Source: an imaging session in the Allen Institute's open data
# Deep visual cortex on the first day without reward: the response to a familiar picture fades at rest and returns with an eye movement

A mouse that had learned to report picture changes for water was shown its usual pictures, for the first time with the water spout withdrawn. For a quarter of an hour it behaved as if the task were still on, running fast and often stopping dead when the picture changed. Then it gave this up and began to alternate between running and standing still.

Excitatory neurons deep in its primary visual cortex went on signalling changes after the mouse gave up. Standing still weakened their responses far more. At rest, a repeated picture added almost nothing to their summed activity, because the little excitation it caused was cancelled by the suppression of a small, very active group of cells. Yet one glance away from the usual direction of gaze made the next flash about as effective as a different picture was during running. In this circuit, the strength of the response to a well-known image depends heavily on what the legs and eyes have just done.

## The circuit and the experiment

Primary visual cortex receives the retinal image through the thalamus, chiefly in layer 4. Layer 5, beneath it, sends output to other cortical areas and to subcortical structures. The 273 excitatory cells described here lay in one plane 375 µm deep, probably in upper layer 5 or at its border with layer 4. They expressed the calcium indicator GCaMP6f and were imaged 31 times a second in a 139-day-old male mouse, head-fixed on a running disc. Mice normally get their day's water before such passive sessions, so it was probably not thirsty.

The mouse had seen the eight natural pictures in 36 earlier sessions. A picture flashed for 250 ms, followed by 500 ms of grey, and typically repeated ten or more times before another replaced it. The hour held 353 changes and 192 omitted flashes. Five minutes of grey came before and after, and ten showings of a 30-second film ended the session.

"Activity" below means the summed size of calcium events, and a "response" is its rise from just before a flash. Such imaging misses most isolated spikes (Huang et al., 2021, PMC8060029), so it mainly reports bursts. Ranges in brackets and error bars are 95% confidence intervals within this one session.

The code carried by these events was sparse. Pictures drove 174 cells (64%), and 130 of these answered only one or two of the eight. Counting faint fluorescence changes as well broadens the tuning and raises the driven share to about nine tenths. Activity rose within 100 ms and peaked near 150 ms. Even during running, a typical driven cell produced an event on only 7% of the repeats of its best picture.

## The change signal outlasts the behaviour

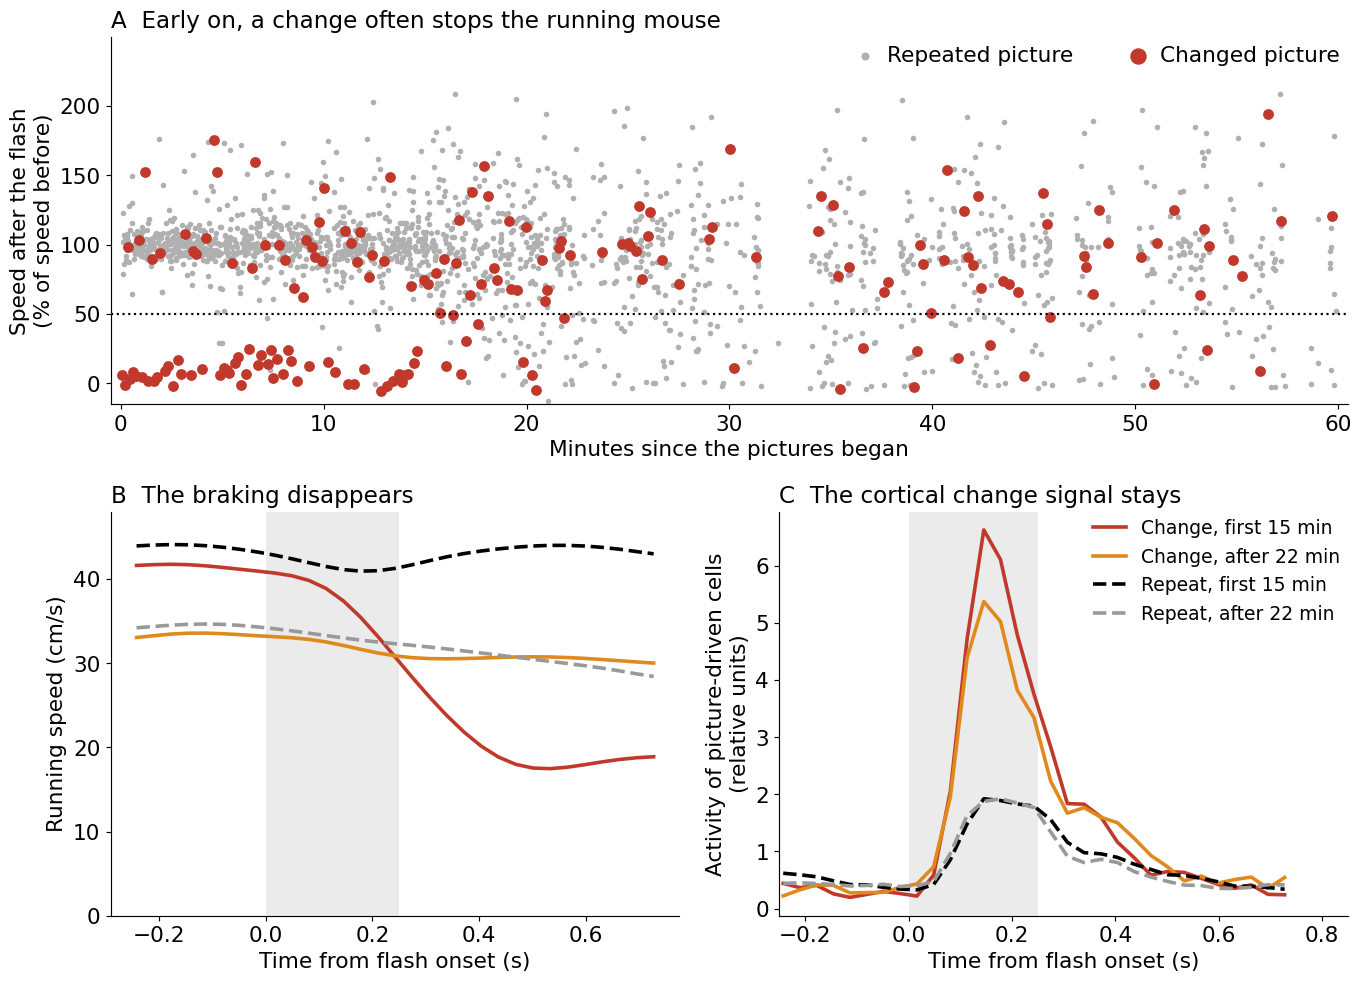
*Speed and cortical activity for flashes that arrived while the mouse was running fast. Panel A leaves out 24 points above 210%, and B uses the colours of C. Grey bands mark flashes in all figures. One relative unit is the response to a repeat during running with the eye steady.*

In the first 15 minutes, the running mouse at least halved its speed after 50 of 85 changes (59%), against 1.5% of repeats. The stops were all or none, taking it from about 43 to 3 cm/s in half a second. They were probably a remnant of the trained act of stopping to lick, though licking was not recorded. After minute 22 they were no longer tied to changes: the mouse slowed that much after 18% of changes and 23% of repeats. Its time spent running fell from 94% to 40%.

The picture-driven cells went on marking changes. During running, they answered a change 3.4 times as strongly as a repeat in the early period (2.8–4.1), and 2.8 times as strongly in the late one (2.2–3.5). The late change response was 82% of the early one (63–107%), so a modest loss is possible. The number of active cells distinguished a change from a repeat about equally well in both periods, scoring 0.86 and 0.84 where 0.5 is chance and 1 is perfect.

Early changes that stopped the mouse drew about 1.6 times the response of those that did not, but this came from differences between pictures. One picture stopped the mouse on 1 of 12 occasions and others on 9 of 10, and pictures with a larger excess of change over repeat response stopped it more often (rank correlation 0.81, on only eight pictures). For any given picture, response size did not predict a stop.

These cells therefore seem to supply evidence that something has changed, whether or not the animal uses it. A reasonable guess is that the habit was abandoned in circuits downstream.

## At rest, a repeated picture barely moves the population

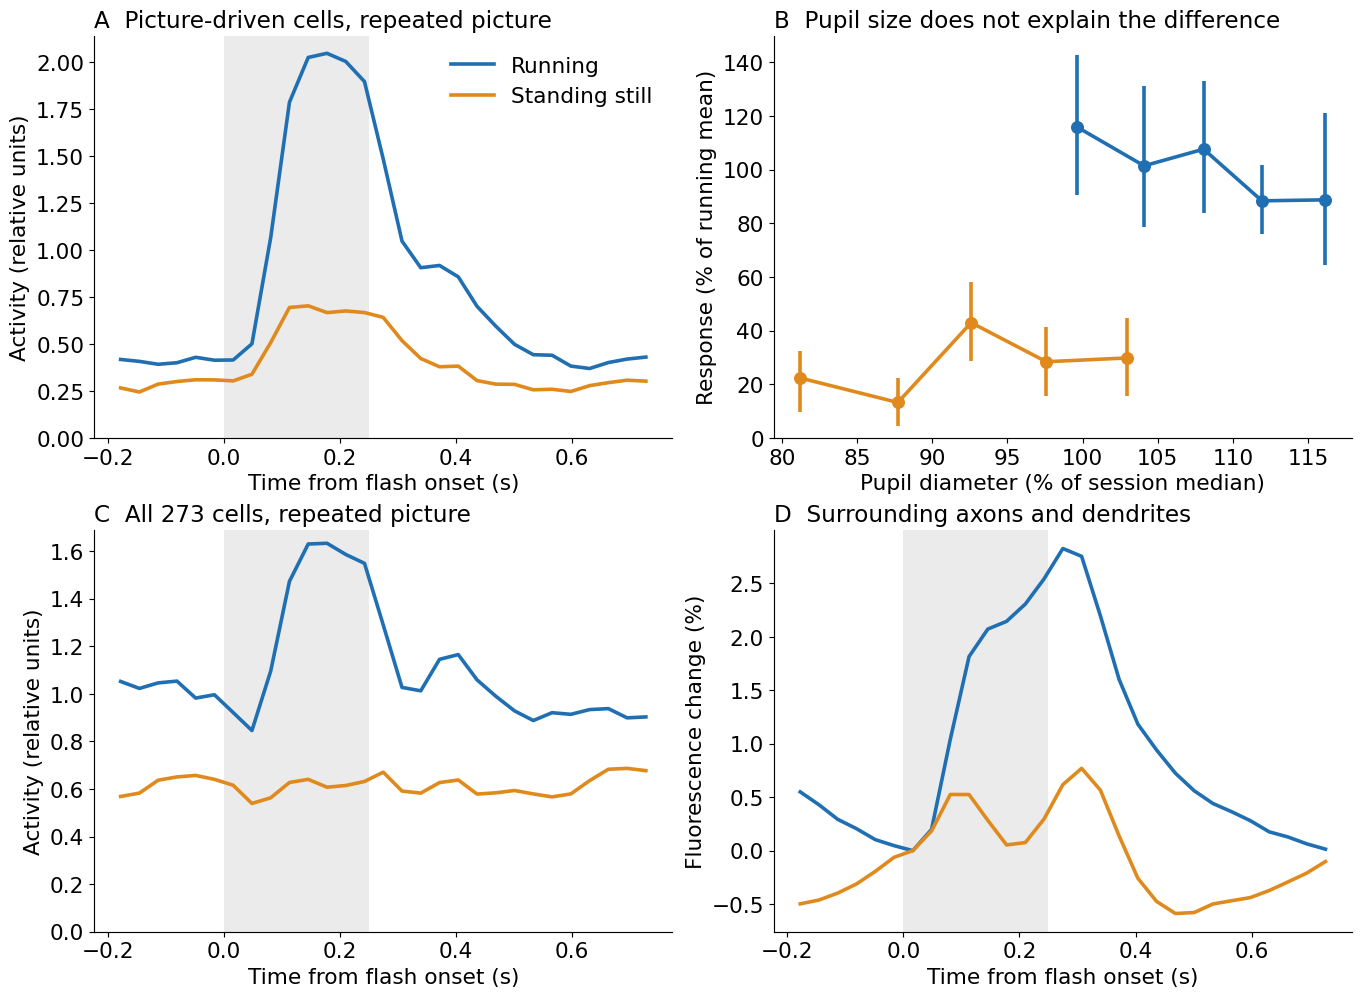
*Running and rest compared over the last 38 minutes, when the two alternated.*

When the mouse stood still, the driven cells' response to a repeat fell to 28% of its running size (21–36%). Changes kept 41% (29–58%). Of 76 well-driven cells identified in the earlier part of the hour, 73 responded less at rest. Even cells chosen for responding at rest gave, on other trials, only 45% of their running response.

The switch was quick. The response was below half within a second of stopping, and it stayed near a quarter through long pauses. Fast running gave no more than slow running. The pupil was smaller at rest, but at similar pupil sizes the resting response was still 25% of the running one, and at similar gaze directions 22%. Cells did not appear to slip out of focus, since their baseline brightness differed between the two states by about half a percent or less.

Summed over all 273 cells, activity during a repeated flash was 1.40 times that in the preceding gap when the mouse ran. At rest the ratio was 1.00 (0.87–1.12). The picture nevertheless still shaped which cells were active. Their fluorescence identified it on 93% of held-out resting flashes, against more than 99% during running and 12.5% by chance. Detected events alone gave 57% at rest and 93% during running, so much of the resting information lay in small or lingering signals. The glow left by earlier repeats was enough for 70%, and light from surrounding tissue may also contribute.

The neuropil, the mesh of axons and dendrites around the cells, changed its time course too. During running it gave one broad wave. At rest it gave two small humps, about 100 and 310 ms after onset, the second starting before the picture had disappeared. That spacing recalls the 5 Hz oscillation that familiar stimuli evoke in mouse visual cortex (Gao et al., 2021, PMC8018737), although two humps do not establish a rhythm.

Running is known to enhance visual responses in this area, through changes that involve several classes of inhibitory neuron and go beyond simple disinhibition (Pakan et al., 2016, PMC5030095). A plausible reading here is that repetition leaves the input close to the threshold for bursting. A moderate loss of drive at rest would then remove most of the bursts while leaving the selectivity intact.

## Adaptation takes one flash, and a glance away overrides it

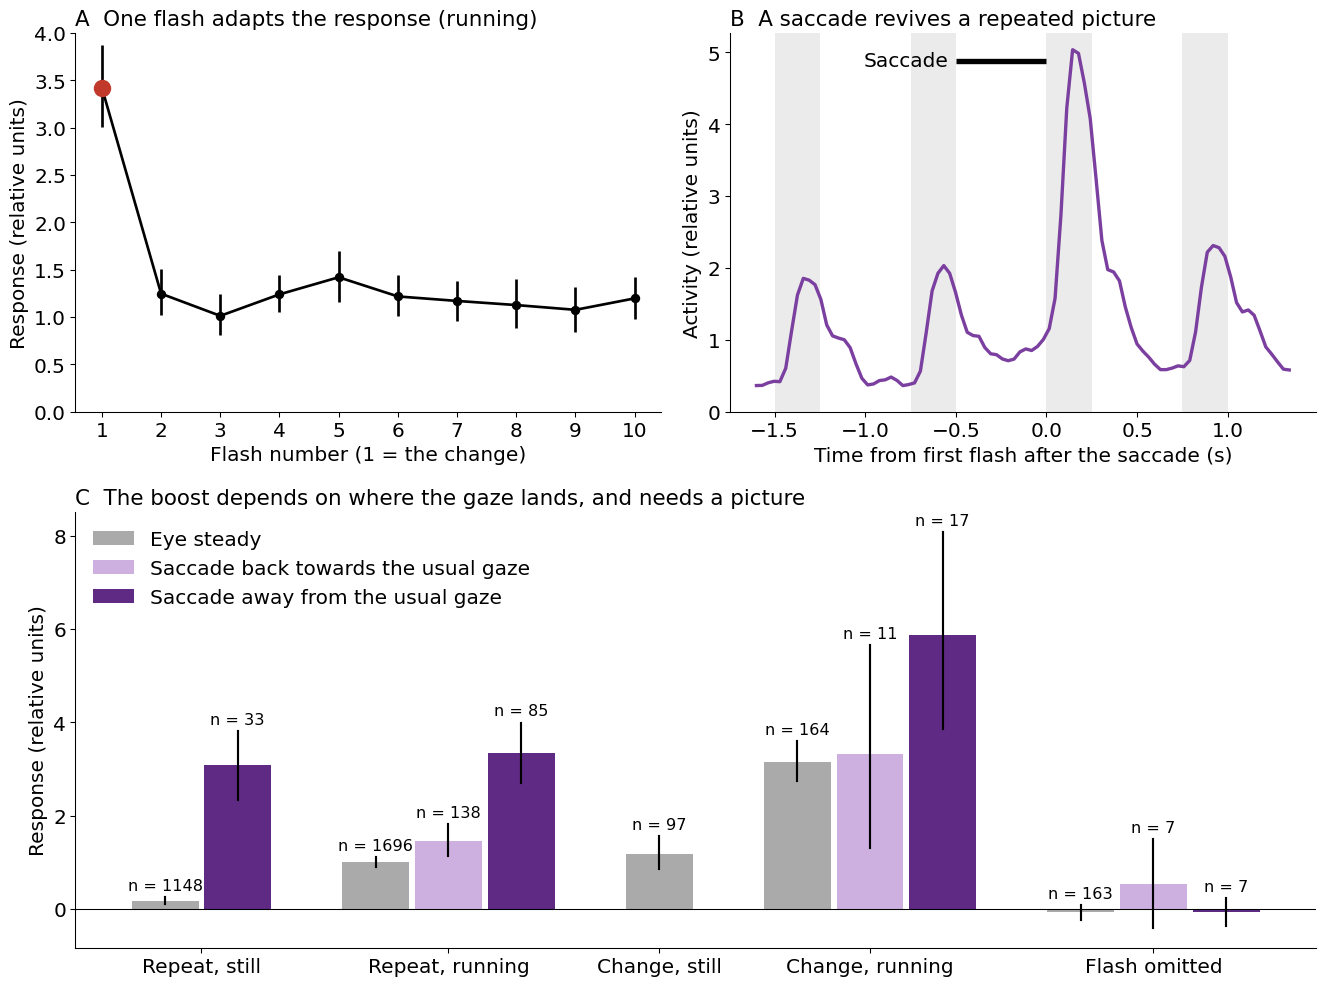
*Responses of the picture-driven cells. Panel B averages 157 isolated saccades made while the screen was grey between two flashes of the same picture. In C, the usual gaze is the eye's typical direction during running, and conditions with five flashes or fewer are left out.*

Across all running periods, a change evoked 2.7 times the response to a repeat (2.4–3.1). The whole decline was complete by the second flash, 750 ms later. Among 153 cells with a clear best picture, 34 declined significantly with repetition and only three grew. Changes and repeats of the same picture engaged similar sets of cells (pattern correlation 0.71, against 0.13 for different pictures). One skipped flash allowed partial recovery, to 1.6 times the repeat response. This is the expected behaviour of synapses that weaken with use and recover over seconds, a mechanism that has been proposed as the memory for this task (Hu et al., 2021, PMC8480767).

The less expected result came from the eye. The mouse made about 7 to 15 saccades, or rapid gaze shifts, per minute. When an isolated saccade fell in the grey gap, the next flash of the unchanged picture evoked 2.6 times the response of the flash before (2.0–3.6). One flash later the boost was gone.

What mattered was where the gaze landed. During running, a saccade away from the usual direction raised the repeat response to 3.3 relative units (2.7–4.0), matching the 3.1 evoked by a real change. A saccade of similar size back towards the usual direction gave only 1.5 (1.1–1.8). The difference remained when running speed was steady.

At rest, 33 of 36 saccades before a repeat led away from the usual gaze. They raised the response from 0.2 to 3.1 units (2.3–3.8), about the level they produced during running. The resting cortex was thus well able to respond. Merely holding the eye to that side left the response at about 0.3 units. The movement alone also did little: saccades on the long grey screens evoked about 0.4 units, and 14 saccades before omitted flashes were followed by no measurable response.

The simplest explanation is that adaptation is tied to position on the retina. A glance away puts the picture on fresh inputs, whereas a return puts it back on well-used ones. That may not be the whole account. Glances away also raised the response to real changes during running, from 3.1 to 5.9 units on 17 occasions, and at rest they made a repeat far more effective than a real change, which gave 1.2 units. Either different pictures partly adapt the same inputs, or these saccades bring a brief rise in excitability. The pulvinar nucleus of the thalamus is known to send this area a non-visual saccade signal (Miura and Scanziani, 2022, PMC9534749), and a burst of arousal could contribute as well.

The mouse seldom treated its own eye movements as changes. In the first 15 minutes it stopped after only 2 of 45 repeats that followed a saccade. Those repeats averaged 1.8 units against 3.7 for changes, so this does not show that the brain actively discounted the boost.

All these ratios describe calcium events, which emphasise bursts. In continuous fluorescence the effects during running were smaller: 1.6-fold for a change, 1.8-fold for a glance away and 1.2-fold for a return.

## A minority of cells fills the gaps

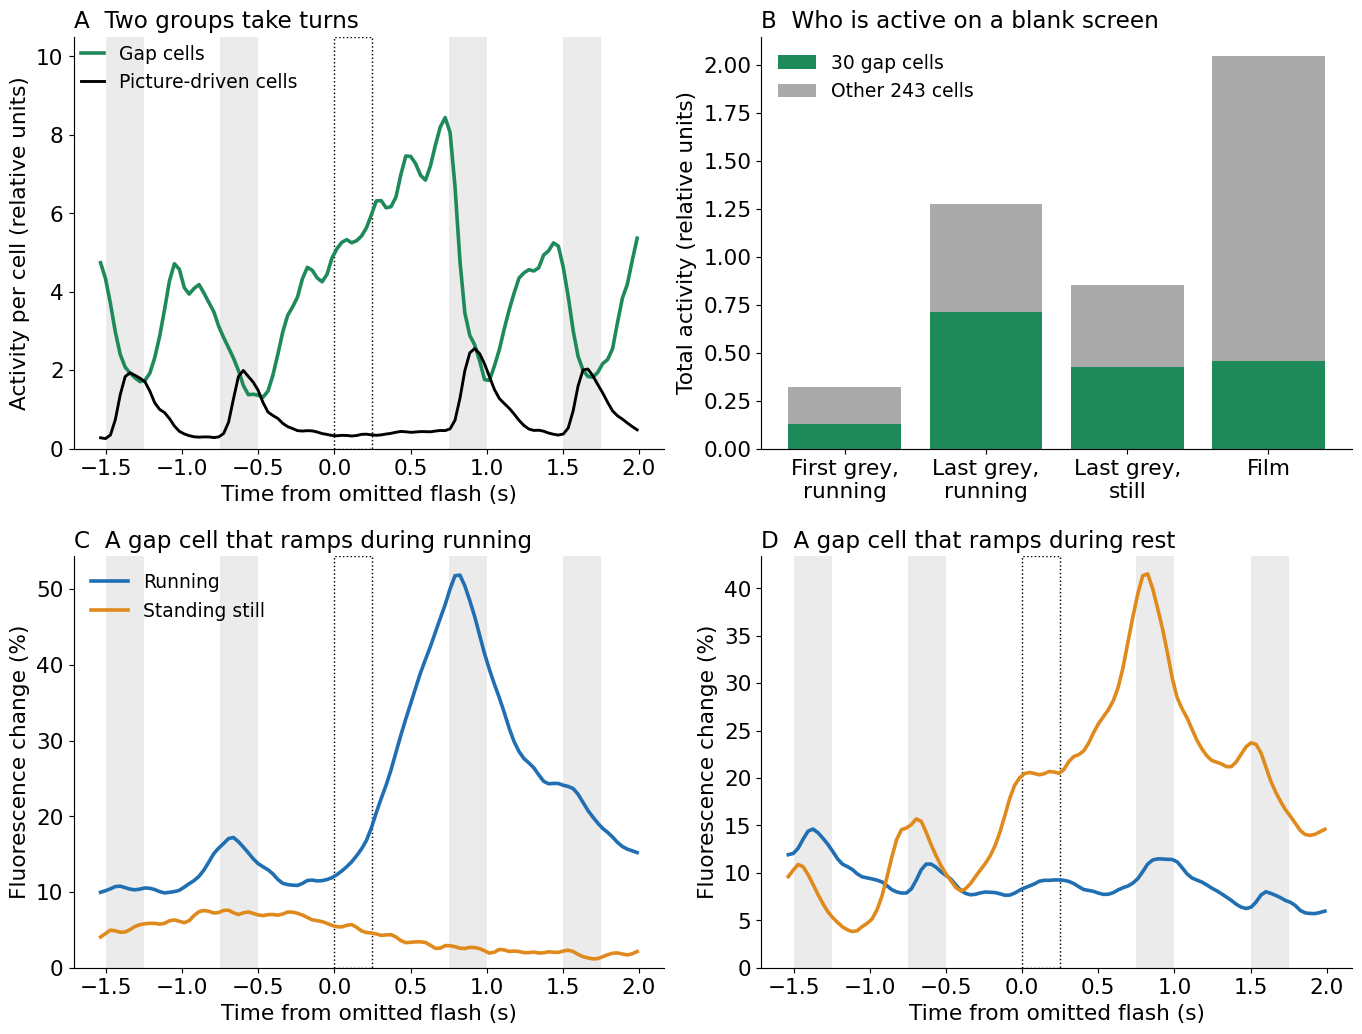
*The dotted box marks the omitted flash. Panels C and D show two of the clearest single cells.*

Thirty cells (11%) worked in opposite phase to the rest, though two touching pairs may each be one neuron. Each flash cut their activity to about 40% of its level in the gap, and they recovered during the grey. Only two of these gap cells were also driven by a picture. At rest, their loss during a flash offset about nine tenths of the driven cells' gain, which is why the summed activity stayed flat.

When a flash was omitted, the driven cells did nothing. The gap cells kept climbing, to 1.6 times their usual gap level (1.3–2.0), until the next picture cut them off. This ramp was concentrated in very few neurons. Three cells supplied 89% of the group's increase, and only five cells in the whole plane had an individually significant event response to omissions over the full hour.

Different cells carried the ramp in different states. The two strongest ramping cells during running were almost silent during omissions at rest, when others took over. Those two also faded late in the hour, and the group's ramp during running fell from 1.8-fold in the first half to 1.0 (0.6–1.6) in the second. Each gap cell's preference for running or rest tended to carry over to the final grey screen (rank correlation 0.63), so it did not depend on the flash sequence.

Similar ramps are prominent in the VIP class of inhibitory neurons in the upper layers, where they were rare among excitatory cells (Garrett et al., 2020, PMC7043888). They need not signal a violated expectation. The group's ramp here began in ordinary gaps and showed no sharp step when the flash was due, as expected of spontaneously active cells escaping from picture-driven inhibition. It did overshoot their level on prolonged grey, mainly at rest, and two cells that ramped at rest were nearly silent on the final grey screen. That leaves room for a rebound or a timing signal.

## Blank-screen activity has its own leaders, and grows

The gap cells produced 16% of the plane's activity during flashes but 53% during the final grey screen. Just seven cells supplied half of all activity on that screen, whereas it took 33 to supply half during the film.

Spontaneous activity showed little trace of the picture code. Driven cells that preferred the same picture were barely more correlated on the final grey than other pairs (0.013 against 0.007). That difference was not significant in continuous fluorescence and was absent on the first grey. Pairs that fluctuated together from flash to flash did have a weak tendency to do so on grey (correlation across pairs, 0.12–0.15). Five minutes of sparse activity could hide faint replay, but shared background input is enough to explain what was seen.

The two grey periods were strikingly unequal. At similar running speeds, the plane was four times as active after the pictures as before, with four cells supplying 60% of the rise. Running was continuous at first but came in short bouts at the end, with a wider pupil. A roughly twofold difference remained at matched pupil size, although that compares early running mostly with late rest. Slow neuropil fluctuations also more than doubled. Activity between flashes had already reached about twice the first grey level within five minutes of the pictures starting, which is fast for a gradual drift of focus. One guess is that sustained running in anticipation of the task holds this layer unusually quiet. An after-effect of visual stimulation would fit too.

## A stable total hides shifting contributors

During running, the summed response to repeats late in the hour was 99% of its early value. Individual cells were much less constant. Between the first 15 and the last 25 minutes, 32 of 82 well-driven cells more than doubled their activity to their best picture and 25 more than halved it. Random trial variation would produce about 18 such cases in all. The population's response pattern correlated at 0.54 across the hour, against 0.82 within either period.

The code stayed readable: fluorescence patterns from the first 22 minutes identified 99% of later repeats during running. The shift was gradual, continued well after the braking had ended, and remained at matched gaze direction.

Part of it may be optical. The tissue slid about 11 µm sideways during the hour, nearly a cell's width, and the cells' baseline brightness drifted steadily, as it would if the focus were creeping too. However, the response changes did not track brightness, and several cells that lost their picture response still produced large calcium transients late in the hour. Some real redistribution of excitability therefore seems likely, though this session cannot separate the passage of time from the loss of engagement as its cause.

## Few active cells respond to nothing

Sixty-three cells had no detectable event response to pictures, gaps or omissions. The film recruited 32 of them. Altogether 185 cells (68%) followed the film repeatably, and it evoked twice the average activity of the picture hour. Responses to the film adapted as well, its first showing evoking about twice the activity of later ones.

That left 31 cells (11%) tied to nothing shown. All produced calcium events, but together they contributed under 4% of the total. Twenty-six had faint picture-locked fluorescence, which could be undetected spikes or light from neighbouring cells. Neurons that never lit up would not have been counted at all. Among those that did, much of the apparent silence probably reflects how little eight still pictures, seen over and over, offer to narrowly tuned neurons.

